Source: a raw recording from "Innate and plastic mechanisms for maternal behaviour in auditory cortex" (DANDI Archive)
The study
Pups away from the nest emit ultrasonic distress calls, and virgin females can learn to retrieve them while co-housed with a mother and litter. The authors imaged excitatory or inhibitory neurons in female auditory cortex during pure tones, pup calls and calls made faster or slower, to ask how much call sensitivity is innate and how pup experience and oxytocin shape it.

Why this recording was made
It is one of many, collected to compare responses across sounds and between naive and pup-experienced females. EV30 is a co-housed C57BL/6 virgin, imaged by two-photon in left auditory cortex in vivo. A calcium indicator (not named) in excitatory neurons brightens as calcium rises with firing. Tempo-morphed pup calls were played; the session name suggests call j1a, listed as non-prototypical. Sound times are not stored, so brightening cannot be tied to a call. One grey panel shows 58.62 s (230 frames, about 0.26 s apart), an excerpt from raw frames 1130-1363 of 2020. A 5-frame (1.3 s) running mean and spatial smoothing blur brief events; flickering grain is photon noise. Contrast is fixed; motion and bleaching are uncorrected. Scale is not recorded, and the view may be rotated or mirrored.

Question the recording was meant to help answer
Do excitatory neurons in a pup-experienced female respond to pup calls of different tempo, and which cells, if any, change brightness?

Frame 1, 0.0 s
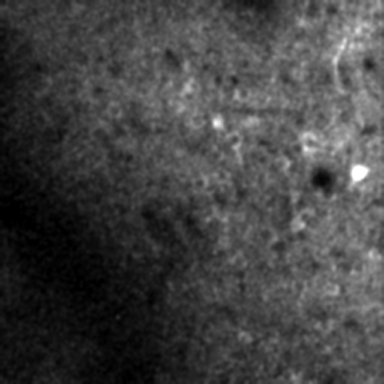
Excitatory neurons of left auditory cortex, most likely pyramidal cells, sit here in a mesh of their own dendrites and axons, the neuropil. Sound-driven input depolarizes them, spikes open voltage-gated calcium channels, and the indicator brightens as it binds the incoming calcium; signals of this kind usually outlast the spikes by up to a second or more. The experiment probes whether pup calls at altered tempos recruit these cells in a female that has lived with pups.

At this moment most cells appear to be at low calcium, since few somata stand out from the diffuse neuropil glow. Several show as faint rings, as expected when the indicator fills the cytoplasm but is kept out of the nucleus; the clearest lies near a round dark gap, probably a blood vessel cut in cross-section. Beyond that gap, one compact, angular cell is bright throughout and saturates the display. It could be firing strongly, or it could be overfilled with indicator, with a breached nucleus and impaired calcium handling; only change over time can hint which. A thin, curved neurite, probably a dendrite, also crosses the plane. One side of the field is dim, perhaps from weak expression or overlying vessels, so silence there means little.

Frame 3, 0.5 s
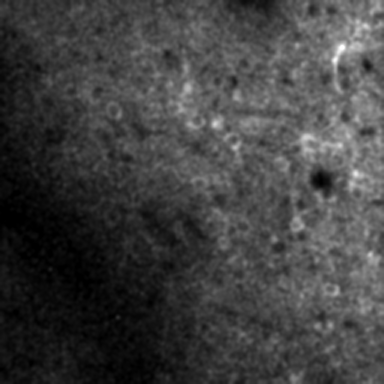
The brain has most likely shifted in depth, bringing a slightly different layer of cells into the optical section, so this is not good evidence of a change in firing. The saturated cell beyond the vessel dims and shrinks within half a second, leaving only a small bright spot beside a fainter cell. Calcium clearance alone rarely empties a strongly active soma that fast, and the 1.3 s averaging should slow any decline further.

Other structures change with it: scattered somata sharpen into rings around dark nuclei, small dark gaps appear in the neuropil, and the curved neurite brightens at one end. Coordinated calcium entry would brighten cells without revealing new nuclei and gaps. The large vessel stays in place, as expected if it runs steeply through the plane. A body movement may have displaced the cortex. The bright cell's loss therefore cannot separate firing from indicator overfilling, and newly visible rings need not be newly active cells.

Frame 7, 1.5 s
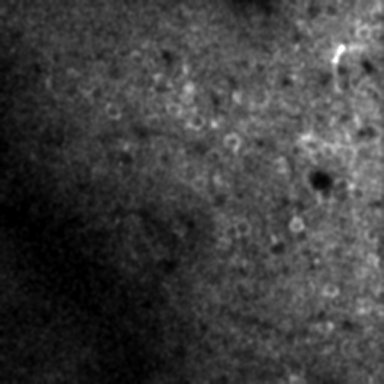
The tissue is still moving through the focal plane, now more gradually, so the changing cells are probably being cut at new depths rather than switching their firing on or off. The best evidence comes from a structure that carries no indicator: a thin dark streak, probably a capillary lying in the plane, fades into the neuropil over this second, which neuronal calcium alone would not readily explain. The running mean may also stretch a quicker shift into this slow one.

Somata change in both directions. The compact bright cell near the streak shrinks to a small spot, while a neighbour becomes a fuller ring around its nucleus. Beside the large vessel, the remnant of the formerly saturated cell weakens as a dark, nucleus-like centre clears next to it. The curved dendrite stays bright at one end but fades along its tail, as if tilting out of the section. One soma below the vessel brightens into a clear ring; a calcium rise there is possible but cannot be separated from the shift.

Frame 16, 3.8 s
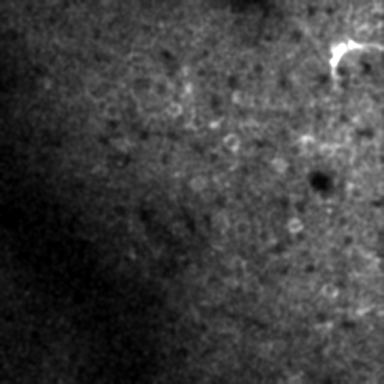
A strongly labelled cell probably fires here. The curved neurite brightens from about 2.8 s, thickens into a saturated, branching body by 3.6-3.8 s, and a second arm lengthens away from it. The rest of the cortex has settled: from about 1.5 to 3.3 s the rings, gaps and faint capillary keep their pattern. So local a change therefore fits calcium entering the shaft and its branches together, lighting a branch point that was already in the plane but too dim to follow. "Dendrite" may be too narrow a label, since the structure could be a branch point or the edge of a soma.

The tissue begins to shift slightly again only near the end of this interval, so a small change of depth could add to the last part of the rise, and saturation hides its true size.

Beside the large vessel, one soma brightens modestly and its dark nucleus becomes hard to see. A small calcium rise, a slight shift or photon grain could each do this. The ringed somata below the vessel and across the field from it persist without a surge. Firing of the branching cell cannot be tied to a call.

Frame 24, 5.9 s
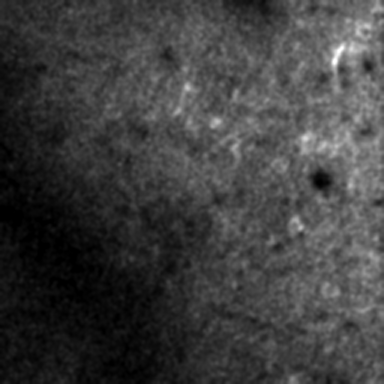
The strongly labelled branching cell falls back toward its resting brightness, and afterwards the cortex moves to a new depth. The saturated shaft narrows from about 4.3 s and is close to its former level by 5.1 s, leaving one curved arm. Most of this decline comes before the faster movement, so calcium clearance after a burst of firing is the likeliest cause, with the running mean stretching it.

From about 5.1 s the tissue moves faster, and the optical section slides off several cell bodies onto what are probably their processes. A ringed soma across the field from the vessel shows this best: its ring narrows at one side and grows a short tail, then opens into a thin forked process as its nucleus is lost. That is how a pyramidal cell would look as the plane passes from its soma to a proximal dendrite, although the running mean may blend two depths. Farther away, another ring gives way to a slender neurite.

Many small dark gaps in the neuropil fade too, which falling calcium would not explain. Beyond the branching cell's decline, no soma shows a separable calcium change, so call responsiveness remains untested here.

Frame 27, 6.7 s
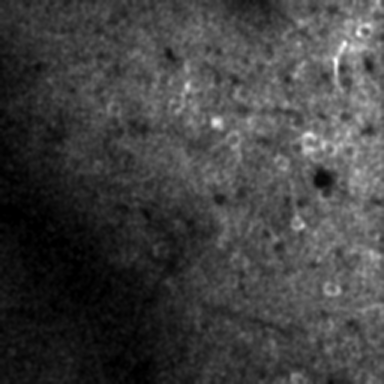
The cortex is probably moving back toward an earlier depth, so the optical section cuts through the middles of the same excitatory neurons again. The cell that had opened into a forked process closes into a ring around its nucleus by 6.4-6.7 s, still trailing a thin tail. This reversal supports the earlier reading that the plane had slid from its soma onto a dendrite. The soma beside the large vessel regains a strong ring, and a fainter neighbour shows its nucleus too.

Structures without indicator return as well: small gaps reopen in the neuropil, and a dark streak, probably the capillary lost earlier, reappears by 6.7 s. Steadier tissue, less blurred by the running mean, could add to the sharpening. Below the vessel, one soma seems to send out a faint, thin process, perhaps a dendrite.

The compact bright cell near the streak brightens without revealing a nucleus. Calcium could contribute, but the rise coincides with the shift, so no call response can be claimed.

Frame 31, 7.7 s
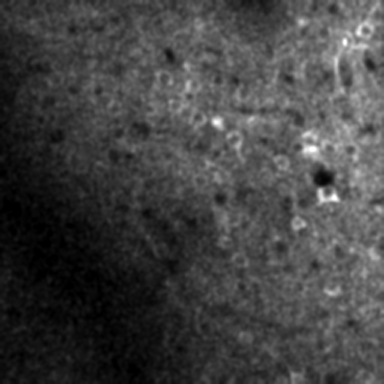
A neuron against the large vessel brightens abruptly here, probably from a burst of firing, while the cortex is still finishing a shift in depth. At 6.7 s only a small dark, nucleus-like notch marked this place; by 7.2 s bright cytoplasm cups it, and by 7.7 s the cup is saturated and angular. The dark centre stays put while the rim brightens, as expected when calcium rises in cytoplasm around a nucleus. With the running mean removed, the rise takes about one scan (0.26 s), so the gradual ramp is an effect of averaging.

Movement may still contribute, because other cells are being recut: across the vessel a soma dims along its far side as its near edge, or an overlapping cell, brightens; a ring farther below becomes a crescent; and the curved neurite is reduced to a bright spot with a side arm.

This is not the cell that was saturated at the start. The two lie on different sides of the vessel, more than two soma widths apart, whereas the tissue has shifted sideways by only a fraction of a soma. The earlier cell does not reappear, although the compact bright cell and the capillary again look as they did in the first frame. Whether the cupped neuron responded to a call cannot be tested here.

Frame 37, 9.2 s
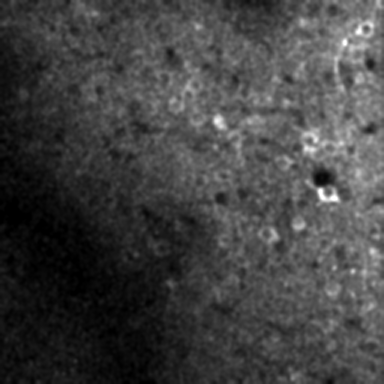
Two neurons below the vessel are bright together at the end of this interval, and calcium entry is a likely cause in both. The cortex drifts a little further until about 8.5 s and then largely holds its depth. From 8.7 s a soma absent earlier emerges as a ring, and by 9.2 s it is clear. It appears after most of the shift is over, in a field whose capillary and compact bright cell look unchanged, so a rise in its own calcium is easier to accept than its arrival in the section. The last of the drift could still add to it.

The strongly labelled neuron against the vessel closes from a cup toward a ring and shows a thin process, probably a dendrite. It stays saturated throughout, so the display could hide a second burst. A process that brightens with its soma would also fit calcium spreading into it.

The drift itself recuts other cells: one soma below the vessel loses its nucleus and becomes a small disc by 8.7 s, and across the vessel a soma regains its nucleus as the bright patch on its near edge fades. The curved neurite now appears to run through its bright spot to a nearby ringed soma, so it may be that cell's dendrite. No brightening can be tied to a call.

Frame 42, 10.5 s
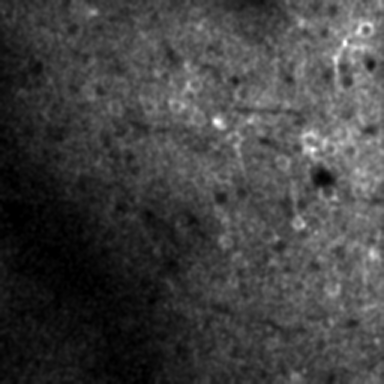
Two excitatory neurons below the vessel lose their brightness while the surrounding tissue stays at the same depth, so falling calcium is the likeliest explanation. The saturated rim against the vessel collapses between 9.7 and 10.0 s and fades to a faint ring around the same dark, nucleus-like centre by 10.5 s. The ringed newcomer nearby fades over the same second. A small jolt near 9.7 s could blur both. But the compact bright cell, the capillary and the other features typical of this depth remain as they were at 8-9 s, which argues that the plane did not move away from these two cells. Clearance after a burst, slightly stretched by the running mean, fits their decline.

This strengthens the case that the rim's brightening at 7.7 s and the newcomer's at 9.2 s were calcium rises. Both cells were active within about two seconds of each other; a shared input could do that, but so could chance.

Below the vessel, the disc-like soma regains a ring and shows a thin process from 10.0 s, supporting the probable dendrite glimpsed at 6.7 s. The tailed soma shows a longer process. Neither surges, and no brightening can be tied to a call.

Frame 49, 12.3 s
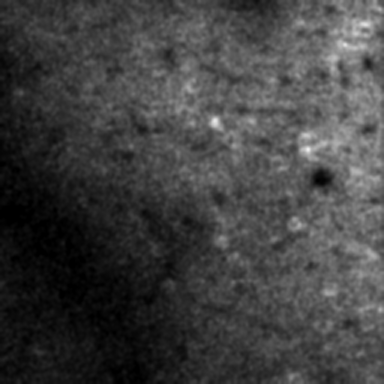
The cortex stays nearly still until about 11.3 s, then probably moves quickly, so the loss of distinct cells afterwards does not show that excitatory neurons fell silent. During the quiet phase the tailed soma, the soma across the vessel and the branching neurite keep their forms without a clear surge, which suggests no large, sustained calcium rise in them. One soma near the dim side does brighten into a small disc from about 10.8 to 11.8 s in otherwise unchanged surroundings, so it may have fired briefly.

From 11.8 s, rings and thin processes fade together. By 12.0-12.3 s the ringed soma joined to the neurite breaks into parallel bands, as expected if tissue jerks during line-by-line scanning and the running mean overlays displaced copies. Several somata also shift slightly the same way. Gaps without indicator and the presumed capillary blur too, so falling calcium is not needed to explain the change. A depth shift may add to it: the dark notch against the large vessel disappears with its faint rim. Body movement is a likely cause, but no behaviour is recorded here, and no call response is separable.

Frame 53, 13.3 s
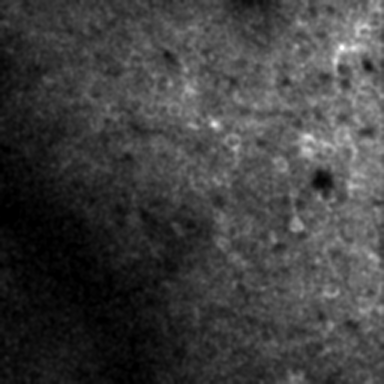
The cortex is probably settling after the jerk, so the same excitatory neurons come back into clean section; this is not evidence that they resumed firing. Recovery is gradual, as expected while displaced copies drop out of the running mean. The bands beside the curved neurite resolve into a continuous bent process and a separate ringed soma. The tailed soma regains its ring by 13.1-13.3 s, and several rings near the large vessel sharpen. Small gaps without indicator sharpen too, and the dark notch against the vessel reappears, which calcium would not explain.

The depth is not simply restored. Below the vessel, a ringed soma becomes a filled, tapering body, and a thin process extends from its tip, clear by 13.1 s. This pyramidal outline suggests the plane now grazes cytoplasm and a dendrite rather than the nucleus, strengthening the earlier dendrite reading. A small calcium rise cannot be excluded, but no soma shows a separable call response.

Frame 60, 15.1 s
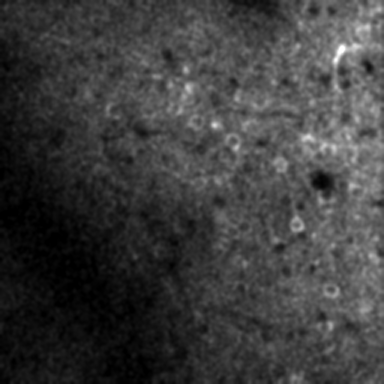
The cortex finishes settling by about 14 s and then holds its depth, so the last changes in the cells come from this recovery rather than from a coordinated change in firing. The section returns to the level it cut at about 1-3 s: the tailed soma is again a full ring, the compact bright cell is small, and the presumed capillary is paler. Early in the interval the running mean still mixes in displaced scans, and as these drop out the rings farther from the vessel complete themselves.

Below the vessel, the filled, tapering soma opens into a ring around a dark nucleus by 14.3-14.6 s, supporting the reading that the plane had grazed its cytoplasm. Its probable dendrite is traceable toward the next soma up at 14.8 s. That upper soma grows brighter and its nucleus is hard to make out, much as at about 3-4 s when the tissue lay at nearly this depth.

The curved neurite brightens somewhat and keeps its shape. The tailed soma shows no clear surge. With movement now small, later brightening of single cells should be easier to read as calcium, but no such event is separable here.

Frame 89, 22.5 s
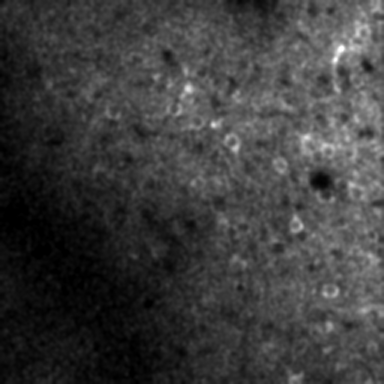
One excitatory neuron probably has a brief calcium rise here on a cortex that is now holding still. A soma just beyond the ring farthest below the vessel is only a faint patch at 15.1 and 16.4 s, stands out as a bright ring from 16.6 to 17.7 s, strongest near 17 s, and is faint again by about 18.2 s. Its surroundings do not change as it brightens: the neighbouring ring does not surge and no structure is lost from the rest of the field. That makes a shift in depth an unlikely cause, and brightening of cytoplasm around a dark nucleus fits a short burst of spikes. The ring lasts hardly longer than the 1.3 s averaging window, so the signal itself filled only one or two scans, 0.25-0.5 s. That is short for a slow indicator and leaves this a modest candidate. Without sound times, a call response cannot be distinguished from spontaneous firing.

The other neurons stay quiet to 22.5 s. The tailed soma, the tapering soma and the curved neurite show no clear surge. Fading and sharpening of thin dendrites and capillaries from moment to moment is no larger than the photon grain, so it does not show that the plane moved.

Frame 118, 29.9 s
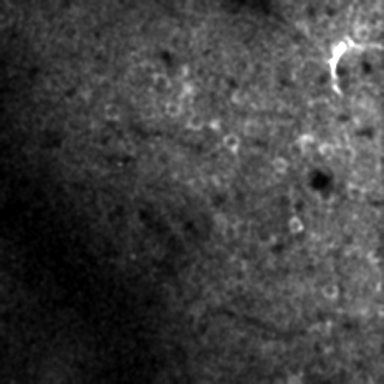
Several excitatory neurons brighten one after another while the cortex holds its depth, making this the most active interval so far. First, an angular soma at the curved neurite's far end flares from about 23.8 to 25 s and brightens again, more weakly, near 26 s. Next, a small soma near the tailed one brightens from about 24 to 27.4 s in two steps, and a faint soma between it and the tapering soma follows at 26.6-28 s. Last, the strongly labelled cell that includes the curved neurite lights up from about 28.9 s: its shaft thickens, a side arm appears, and by 29.9 s both shaft and arm saturate.

Each change stays within one cell. The tailed soma, the tapering soma, the rings and the large vessel keep their forms, so calcium entry explains these rises better than movement. The stepwise courses also fit repeated bursts of spikes. The branching cell shows the same shaft and arm as at 3.8 s, which suggests it fired then as well.

The staggered timing could reflect a series of sounds, activity passing through a local network, or unrelated spontaneous firing. Without sound times these cannot be told apart.

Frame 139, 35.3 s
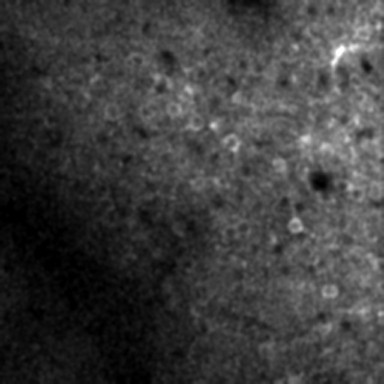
The strongly labelled cell returns to its resting brightness after its flare, most likely as calcium is pumped out and firing stops. Its shaft is brightest near 30 s and its lower arm near 30.5 s; the arm then fades first, the shaft narrows by about 32 s, and by 35.3 s a short curved piece and a weak side arm remain, much as before. The running mean stretches this course, and saturation hides the true peak, so the decay cannot be timed closely.

The tissue holds its depth throughout. The large vessel, the rings and the distant somata keep their places and outlines, and movement that carried the branch point out of the section should have changed them too. The slightly later peak in the arm could mean that calcium there rose or cleared later than in the shaft, but it could also come from averaging.

No other neuron shows a separable rise. The tapering soma keeps its probable dendrite, the disc-like soma and the tailed soma do not surge, and small changes in thin processes and capillaries are within the photon grain. The branching cell's flare cannot be tied to a call.

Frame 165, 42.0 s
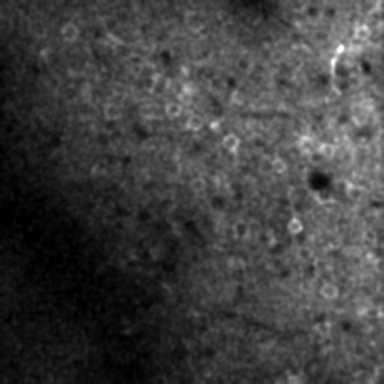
The disc-like soma beside the vessel probably has a brief calcium rise, and a distant group of neurons brightens later, all on a steady cortex. The disc-like soma brightens by about a fifth at 36.3-37.4 s and is back near its usual level by 38-39 s. Neither the vessel nor the neighbouring tapering soma changes with it, so a short burst of firing fits better than a new depth. Its nucleus is hard to see at most times, and the apparent opening and filling of its ring is no larger than the photon grain.

At 41.2-42.0 s a distant ring near the dim side, and a fainter patch close to it, emerge together, and a short neurite nearby follows from 41.7 s. They light up within about a second of one another while tissue elsewhere holds still. Calcium entering a small cluster of cells, or one cell and its process, could do this; these signals are weak, and a very local shift cannot be fully excluded.

The tailed soma and the tapering soma do not surge, and the strongly labelled cell stays at its resting brightness. None of these rises can be tied to a call.

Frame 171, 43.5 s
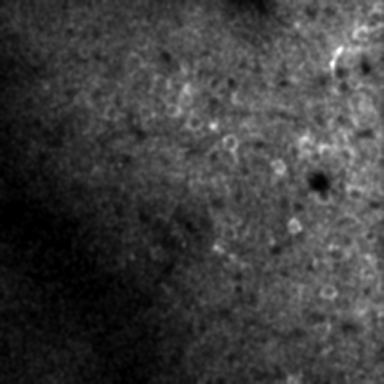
A short, beaded process between the vessel and the dim side brightens, probably because calcium enters one neurite. It appears from about 42.5 s, peaks near 43.3 s and is still visible at 43.5 s. The cortex is nudged sideways by less than a tenth of a soma at this time, too little to carry a new structure into view, and the scans in which the process is brightest show no loss of surrounding rings or gaps. A brief calcium entry in place is therefore more plausible than a neurite arriving in the section. Beads along it could be varicosities or dendritic swellings; their type cannot be told here.

The short neurite near the distant ring, which had lit up just before, fades by about 42.7-43 s together with the ring, as expected if calcium clears from them. The disc-like soma brightens slightly by 43.0-43.5 s without a clear surge. The tapering soma, the tailed soma and the strongly labelled cell show no change beyond the photon grain.

The process and the distant cells were thus active within about two seconds of each other in different parts of the field. Whether a call linked them cannot be tested without sound times.

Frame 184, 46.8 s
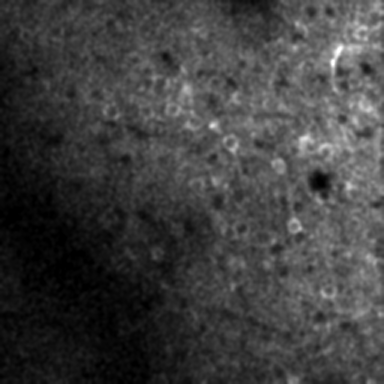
The excitatory neurons are mostly quiet here. The beaded process is gone by 44.0 s, so its brightening lasted little longer than the running mean and the underlying signal perhaps half a second, as a short calcium entry would. No other soma or neurite brightens clearly before 46.8 s.

The cortex is nudged sideways by a small fraction of a soma near 44 s and partly returns, but rings, gaps and the large vessel keep their outlines, so the depth is essentially unchanged. The tapering soma's thin dendrite can be followed beside the disc-like soma at times; its apparent lengthening is within the photon grain and need not mean that calcium spread along it. The disc-like soma dims and brightens only slightly. The strongly labelled cell stays at its resting brightness, and the tailed soma keeps its ring.

A quiet spell of about three seconds in a steady section shows that the brightenings seen earlier are sparse, brief events rather than a continuous change of the tissue. It does not show that the neurons are unresponsive, since it is unknown whether any call was played.

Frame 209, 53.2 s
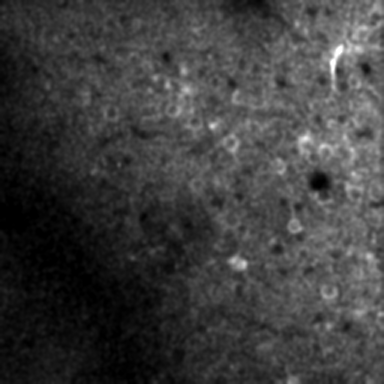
Three excitatory neurons probably fire here while the cortex holds still. The first is a soma beyond the vessel, toward the curved neurite. It brightens at 47.1-47.6 s, falls back, and flares again, more strongly, at 50.7-51.7 s before dimming by 52.2 s. Two separate rises in one place, with unchanged neighbours, fit two bursts of spikes and make this the best candidate for firing so far.

The second is a body below the vessel, near the dim side: it emerges at 51.2 s, peaks near 52.0 s and fades by 52.7-53 s. The third lies about one soma width away and is bright from 53.0 s, as the second fades. The tissue moves sideways by only a trace in these seconds, so one cell cannot have travelled from the first site to the next. Two neighbouring cells active in turn, or two parts of one cell, fit better. Neither site was bright beforehand, and no structure is lost from the rest of the field as they light up.

The tapering soma, the tailed soma and the lower rings do not surge. Neighbours firing in sequence could share an input or drive one another, but no brightening can be tied to a call.

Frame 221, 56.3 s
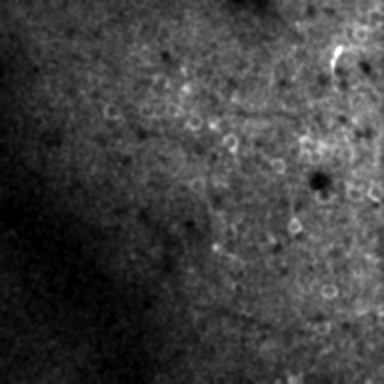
Several excitatory neurons light up in quick succession while the cortex holds its depth. The bright body below the vessel peaks near 54.0 s, then fades and is gone by about 55.3 s. With averaging removed it rises within one scan and falls over several, the shape of a burst followed by calcium clearance. The strongly labelled cell flares at the same time, from about 53.5 s: its shaft saturates and its branch point and side arm show briefly, as at 3.8 and 29.9 s, before dimming by 55.3 s. The disc-like soma brightens near 54.8 s and returns to a dimmer ring by 56.3 s.

At 56.1-56.3 s a bright spot with a thin process appears about two soma widths from the faded body and off to one side of it, so this is another structure rather than the same cell moving on. It occupies the place of the beaded process of 43.3 s and is probably the same neurite or cell active again. On the far side of the vessel a crescent-shaped rim also emerges, probably cytoplasm beside a nucleus.

Rings, gaps and the vessel stay in place, so movement is a poor explanation for these rises. The tailed soma does not surge. None can be tied to a call.

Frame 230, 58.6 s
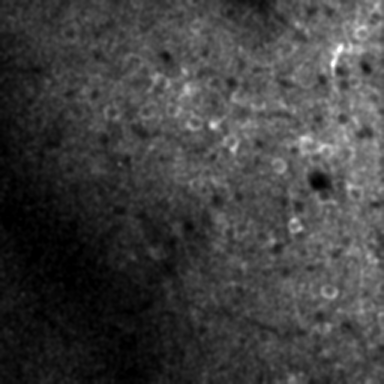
Two brief calcium rises end here in a steady cortex. The spot near the dim side brightens with its thin process, peaks at about 57.1 s at more than twice its resting level, and is nearly gone by 58.4 s. With averaging removed, the signal climbs over about three scans and falls over two more, so it lasted a little over a second, as a burst of spikes and the clearance after it would. It lies where the beaded process lit up at 43.3 s, which makes repeated activity of one neurite or cell the simplest reading.

The crescent-shaped rim beyond the vessel stays bright until 57.3 s and is gone by 57.9 s. Its signal spans about three scans, some 0.8 s, so it is unlikely to be one displaced scan or a flash. The rest of the field keeps its structure during both events, which argues against a shift in depth.

The tapering soma, the tailed soma, the disc-like soma and the curved neurite change only within the photon grain. Several cells have brightened since 51 s, some more than once, but brightness alone shows neither tuning to call tempo nor a response to any call.

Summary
Excitatory neurons in auditory cortex receive sound-driven input, fire, and admit calcium, which brightens the indicator in their cytoplasm around a dark nucleus. Over 58.6 s most somata stayed near neuropil brightness, with no field-wide surge. The movie has two phases. In the first 14 s the cortex moved: it settled within the first second or two, shifted to another depth between about 5 and 8 s, stayed there to 11.3 s, jerked at 12.0-12.3 s and returned to its 1-3 s depth by about 14 s. Rings, discs and processes replaced one another and capillaries changed in step. After 14 s the section held still; thin dendrites, rings and capillaries varied only within photon grain. Against that steady background single cells brightened for about one to three seconds each, probably from bursts of firing: at about 17, 24-28, 30, 37, 41-43, 47, 51-55 and 56-58 s. The strongly labelled branching cell flared three times (3.8, 30 and 54 s). The tailed soma, the tapering soma and the ring farthest below the vessel showed no clear surge.

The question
The movie does not answer whether these neurons respond to calls of different tempo. Sound times are missing, so no brightening can be matched to a call. It does show which cells change. The best candidates are the branching cell, the soma toward the curved neurite (47.4 and 51.2 s), the spot with a thin process near the dim side (43.3 and 57.1 s), two neighbouring bodies below the vessel (52.0 and 54.0 s) and the soma at the curved neurite's far end (24.3 s). The disc-like soma (37 and 54.8 s) and the distant cluster (41-42 s) are weaker, and the soma beyond the lowest ring (17 s) filled only one or two scans. During the moving phase, the neuron cupped against the vessel (7.2-10.0 s) and a nearby ring (8.7-10.0 s) faded while the depth stayed the same, so they too probably fired. All could be spontaneous. Quiet somata are not proof of unresponsiveness: averaging blurs brief events, saturation hides some, and part of the field is dim. One female gives no naive comparison.

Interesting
1. Two cells beside the large vessel outshine their neighbours at different times: one at 0.0 s, another at 7.2-10.0 s. They lie more than two soma widths apart, so they are different cells. In another recording of this mouse (rec_15980536) the second cell's site is only a dark notch at a similar depth, which supports firing over permanent overfilling. I am fairly sure of this for the second cell; the first vanished during movement. A calcium-independent marker and unsaturated imaging would test it.

2. Probable dendrites leave two somata in roughly opposite directions: the tailed soma's points away from the upper capillary, the tapering soma's toward it (6.7 and 13.3 s). They may be basal or oblique branches rather than parallel apical dendrites. I am fairly sure of the directions, but not of the branch type. Tracing sparsely labelled cells in three dimensions would settle it.

3. Brightenings cluster in time, with four cells between 23.8 and 30 s and at least seven sites between 51 and 58 s, separated by quieter spells such as 44-46.8 s. In another recording of this mouse (rec_15980538) the branching structure also flares in a steady field. Shared sound input, spontaneous network activity or arousal could group them. The timing is clear; the cause is a guess. Stored sound times, and depth tracking from labelled blood vessels as done elsewhere (PMC7318612), would test it.

